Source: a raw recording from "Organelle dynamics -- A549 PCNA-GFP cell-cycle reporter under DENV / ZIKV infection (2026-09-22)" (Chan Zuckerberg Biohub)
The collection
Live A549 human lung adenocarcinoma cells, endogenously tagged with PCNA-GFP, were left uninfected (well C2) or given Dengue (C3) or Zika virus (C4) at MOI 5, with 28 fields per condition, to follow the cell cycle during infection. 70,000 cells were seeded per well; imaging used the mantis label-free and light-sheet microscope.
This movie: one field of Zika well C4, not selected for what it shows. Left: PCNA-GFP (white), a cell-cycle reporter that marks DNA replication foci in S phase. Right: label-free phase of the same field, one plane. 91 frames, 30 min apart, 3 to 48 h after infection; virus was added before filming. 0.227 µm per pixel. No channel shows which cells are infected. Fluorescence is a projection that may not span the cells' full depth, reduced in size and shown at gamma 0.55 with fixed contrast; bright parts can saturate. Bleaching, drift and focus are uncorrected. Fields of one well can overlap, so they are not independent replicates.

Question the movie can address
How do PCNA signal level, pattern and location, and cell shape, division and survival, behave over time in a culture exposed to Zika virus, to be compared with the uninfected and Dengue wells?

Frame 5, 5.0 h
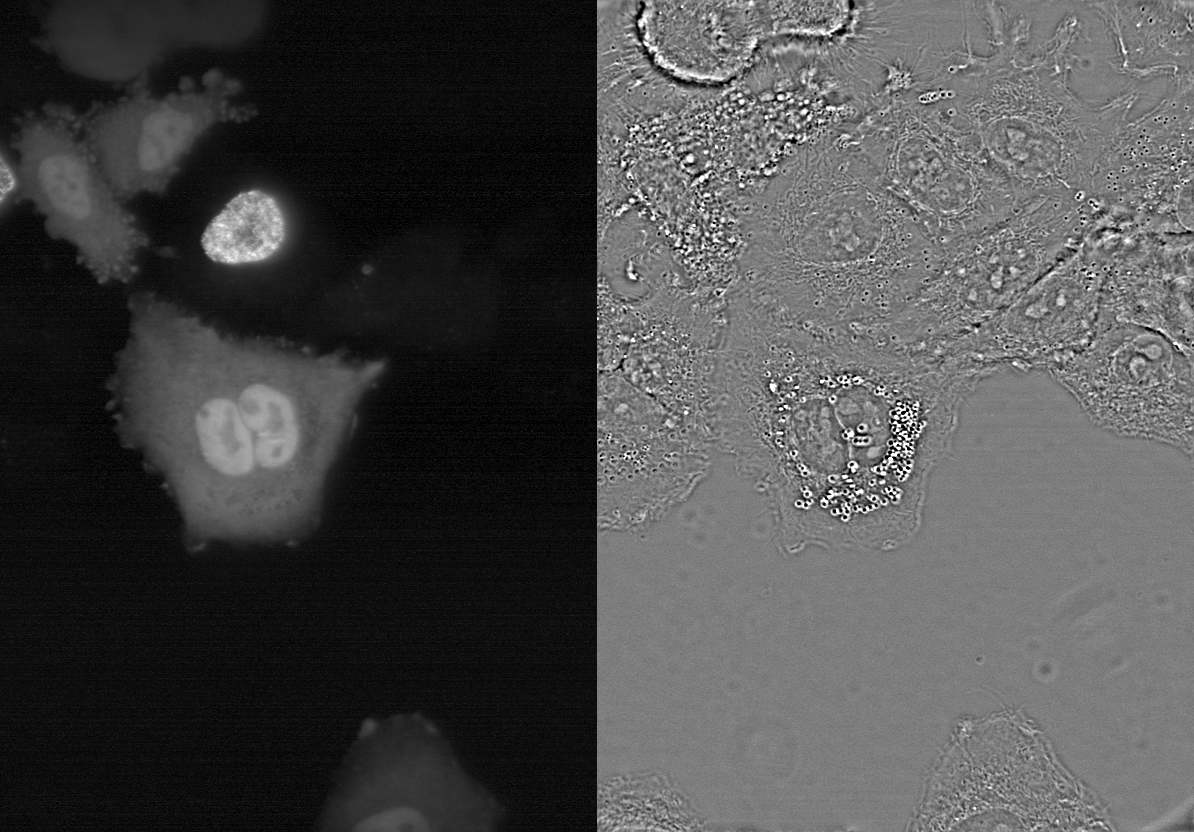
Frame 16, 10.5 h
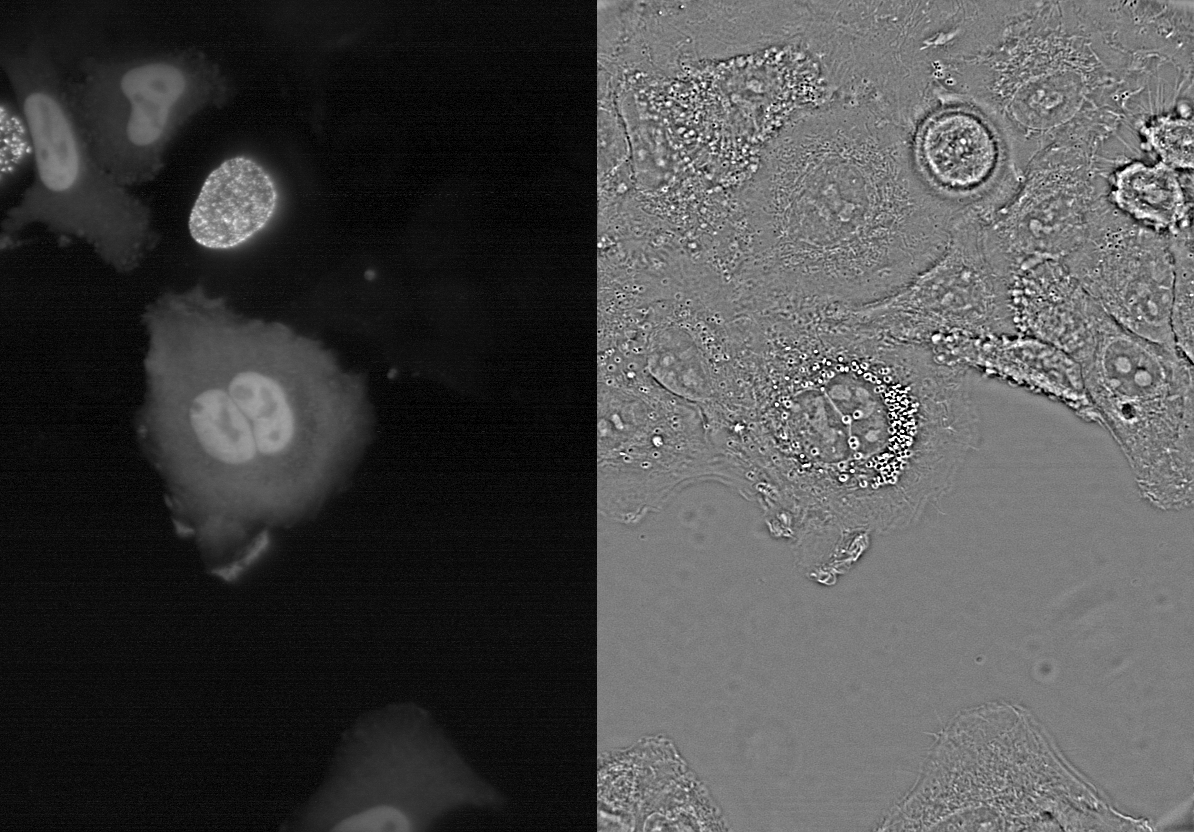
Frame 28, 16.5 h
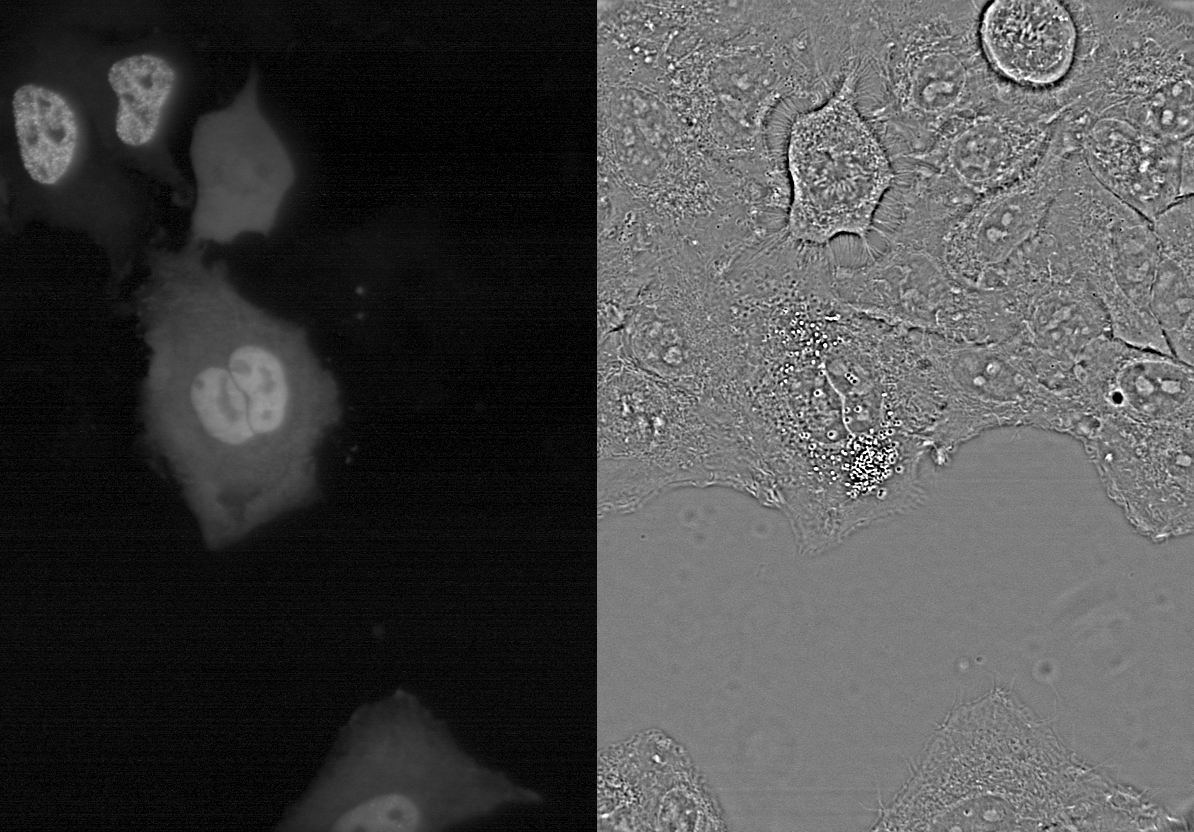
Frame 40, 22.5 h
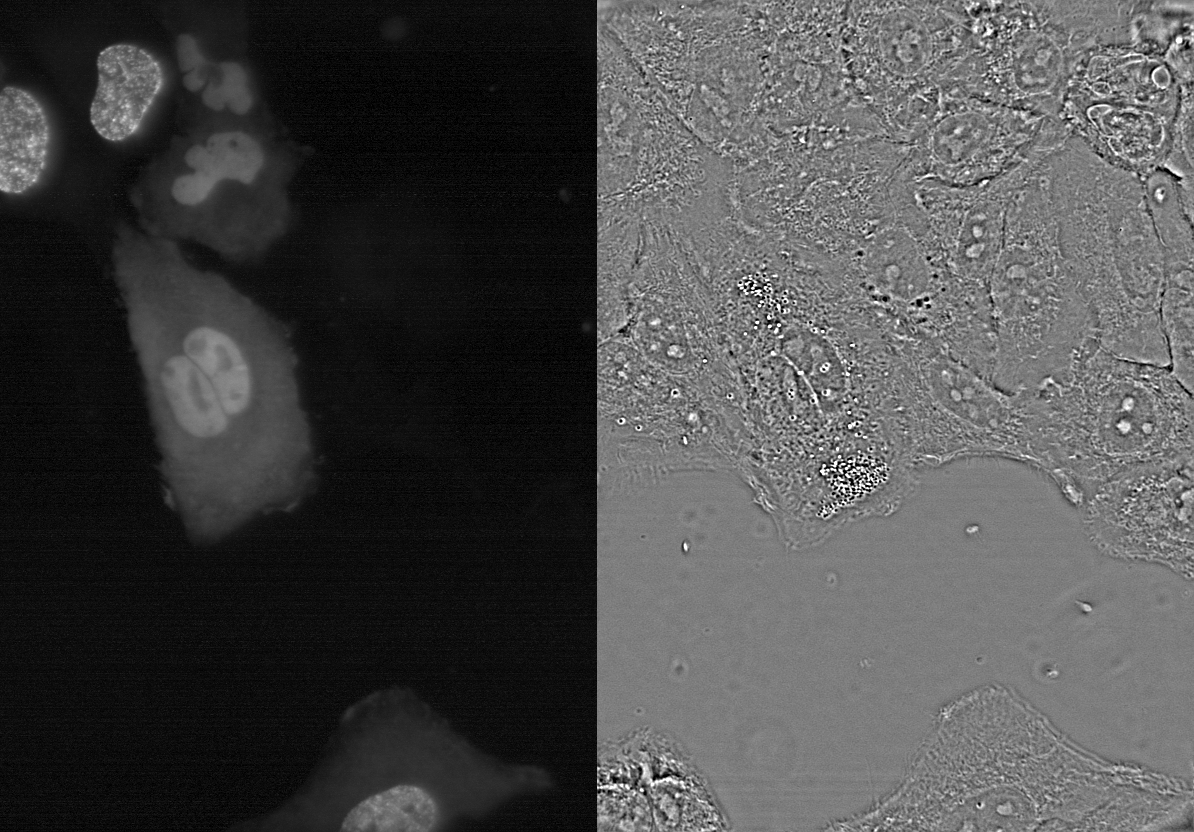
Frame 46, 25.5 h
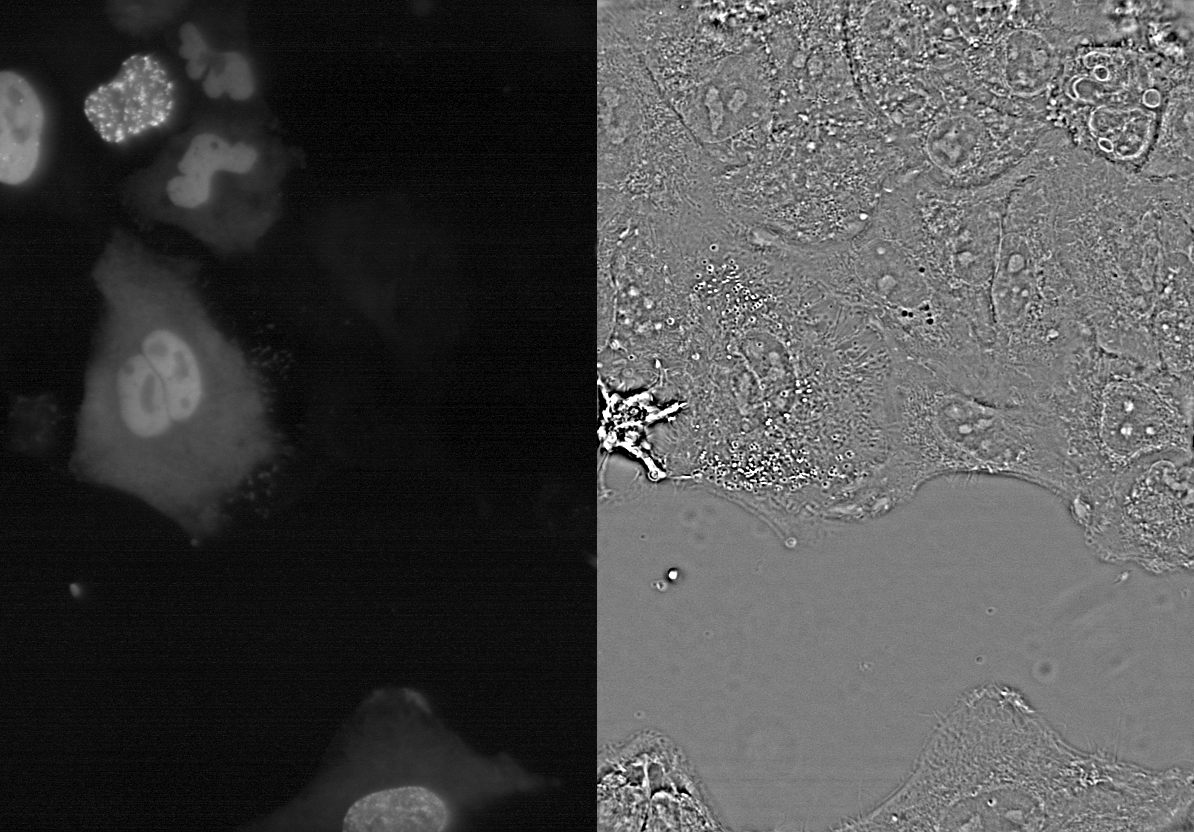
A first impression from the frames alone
Nuclear PCNA recovery may slow with each later mitosis. Seen: the first daughters show nuclear PCNA by 5 h. The 17.5 h pair regains it from 18 h, though in lobed nuclei. The 29 h pair is only weakly nuclear at 31 h. The 37.5 h pair never concentrates it. Inference: nuclear reassembly or import may decline with time after exposure, which would be a graded readout rather than one odd cell. Only four events were seen, one per time, and normal recovery can take 2-4 h, so the trend is tentative.

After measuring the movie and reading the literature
One late division barely refilled its nuclei
PCNA usually returns to new nuclei within an hour or two of division; in this Zika-exposed field one late division (1 of 7 scored in the Zika well, 0 of 7 uninfected) hardly refilled them in 10.5 hours, while a milder average drop at late times also occurs in uninfected cells.

The tests this claim needs cannot be run here: no channel marks infection, there is one well per condition, and scoring was by hand, unblinded and on the clearest divisions only. The control comparison that could be run went against a virus-specific trend.

When a cell divides, its nuclear envelope breaks down and PCNA spreads through the cell; the new nuclei then import it again. The first reader saw four divisions and proposed that this refilling slows the later the division occurs.

Daughters born at 4.5 h reach a nuclear-to-cytoplasmic ratio of about 2 in an hour and 3.4-4.2 by four hours. The 17.5 h pair, despite lobed nuclei, is equally fast (2.1-3.0, then 3.3-8.7). The one scorable 29 h daughter lags by about an hour, below all controls at first, plateaus near 2 and dies. The 37.5 h pair differs in kind: its mother was strongly nuclear half an hour before rounding, yet for 10.5 h the daughter nuclei are barely distinguishable from cytoplasm (pooled ratio 1.1-1.15) although nucleoli are visible. One daughter's single-disc values, 1.1-1.4, partly overlap a slow uninfected daughter. Overlap in the projection may lower the contrast, but a neighbour keeps bright nuclei in the same frames and nothing is saturated.

Across the Zika well, 1 of 7 scored divisions fails in this way. In C4_0214 a 40 h pair refills within half an hour, though one daughter later falls to 1.56. All 12 uninfected daughters from 7 divisions refill. However, the four-hour median falls late in both wells: 3.5 to 1.8 in Zika, 4.7 to 2.6 uninfected. The late values are lower in the Zika well, so some extra slowing is not excluded, but late slowing as such is not viral. One of two dengue divisions, at 40.5 h, is weakly nuclear (1.1-1.3).

The best reading is variation that grows in late culture, plus an occasional failed pair. Its cause is untested. Viral damage to nuclear pores is plausible, since dengue and Zika protease degrades nucleoporins at 24-48 h (PMC7354628), and Zika displaces nuclear PNKP to the cytoplasm (PMC9093132). A spontaneous defective division is about as likely.

The archive has no paper and the record does not mention this. I found no report of failed post-mitotic PCNA return in flavivirus infection in a short search. The next test is blinded, three-dimensional scoring of every division after 30 h in all 28 fields per well, with viral antigen staining at the end.

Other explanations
1. Virus-driven graded slowing: for, lower late C4 medians and the 29 and 37.5 h events; against, no change 4.5 to 17.5 h, prompt refilling at 40 h, fall in C2. About 20%.
2. Light dose, crowding or culture age: for, C2 late fall; against, all uninfected daughters still reached at least 1.76 when followed to +3.5-4 h, so it does not account for the outlier alone. About 45% for the average fall.
3. Spontaneous defective division, perhaps failed cytokinesis (daughters merge in projection; phase shows two nucleolated nuclei): not excludable; 0 of 12 uninfected daughters is too few to rule it out. About 40% for the outlier.
4. Cell-cycle exit: PCNA loss marks quiescence (PMC5464964), but here PCNA is abundant in cytoplasm. About 10%.
5. Projection, overlap or thickness: could lower contrast and shape the exact ratios of the overlapping daughters; unlikely to make the whole effect, because the separate daughters at 0 h have nuclei darker than cytoplasm and a neighbour keeps bright nuclei. About 10%.

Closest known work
PMC7354628 (opened, passages), nearest: dengue and Zika NS2B3 degrades nucleoporins in Huh-7 at 24-48 hpi and damages the envelope. Same: viruses and time window. Differs: fixed cells, no PCNA, no post-mitotic import. Left as new: one live division with near-absent PCNA return, cause unknown.
PMC9093132 (opened, passages): Zika moves nuclear PNKP to the cytoplasm and causes multilobular nuclei. Differs: neural progenitors, other protein, at replication factories.
PMC5180086 (opened, passages): abnormal mitosis and progeny death in Zika-infected progenitors. Differs: histone marker, no import measure.
PMC5464964 (opened, passages): endogenous mRuby-PCNA reporter, disperses at envelope breakdown, falls in quiescence. Differs: no virus.
PMC9168989 (abstract only): SARS-CoV-2 M reallocates PCNA.

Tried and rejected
A uniform PCNA cell without a visible nucleus in uninfected C2_0178 was considered as a control case of lost enrichment; phase shows no clear nucleus, so it may be an anucleate fragment and was not used, but it counts as a possible contrary case. No regression: few events, hand-picked discs, non-independent fields. Other visible divisions in these movies were not scored. C4_0096, C4_0215 and C2_0137 not opened (limit of five).

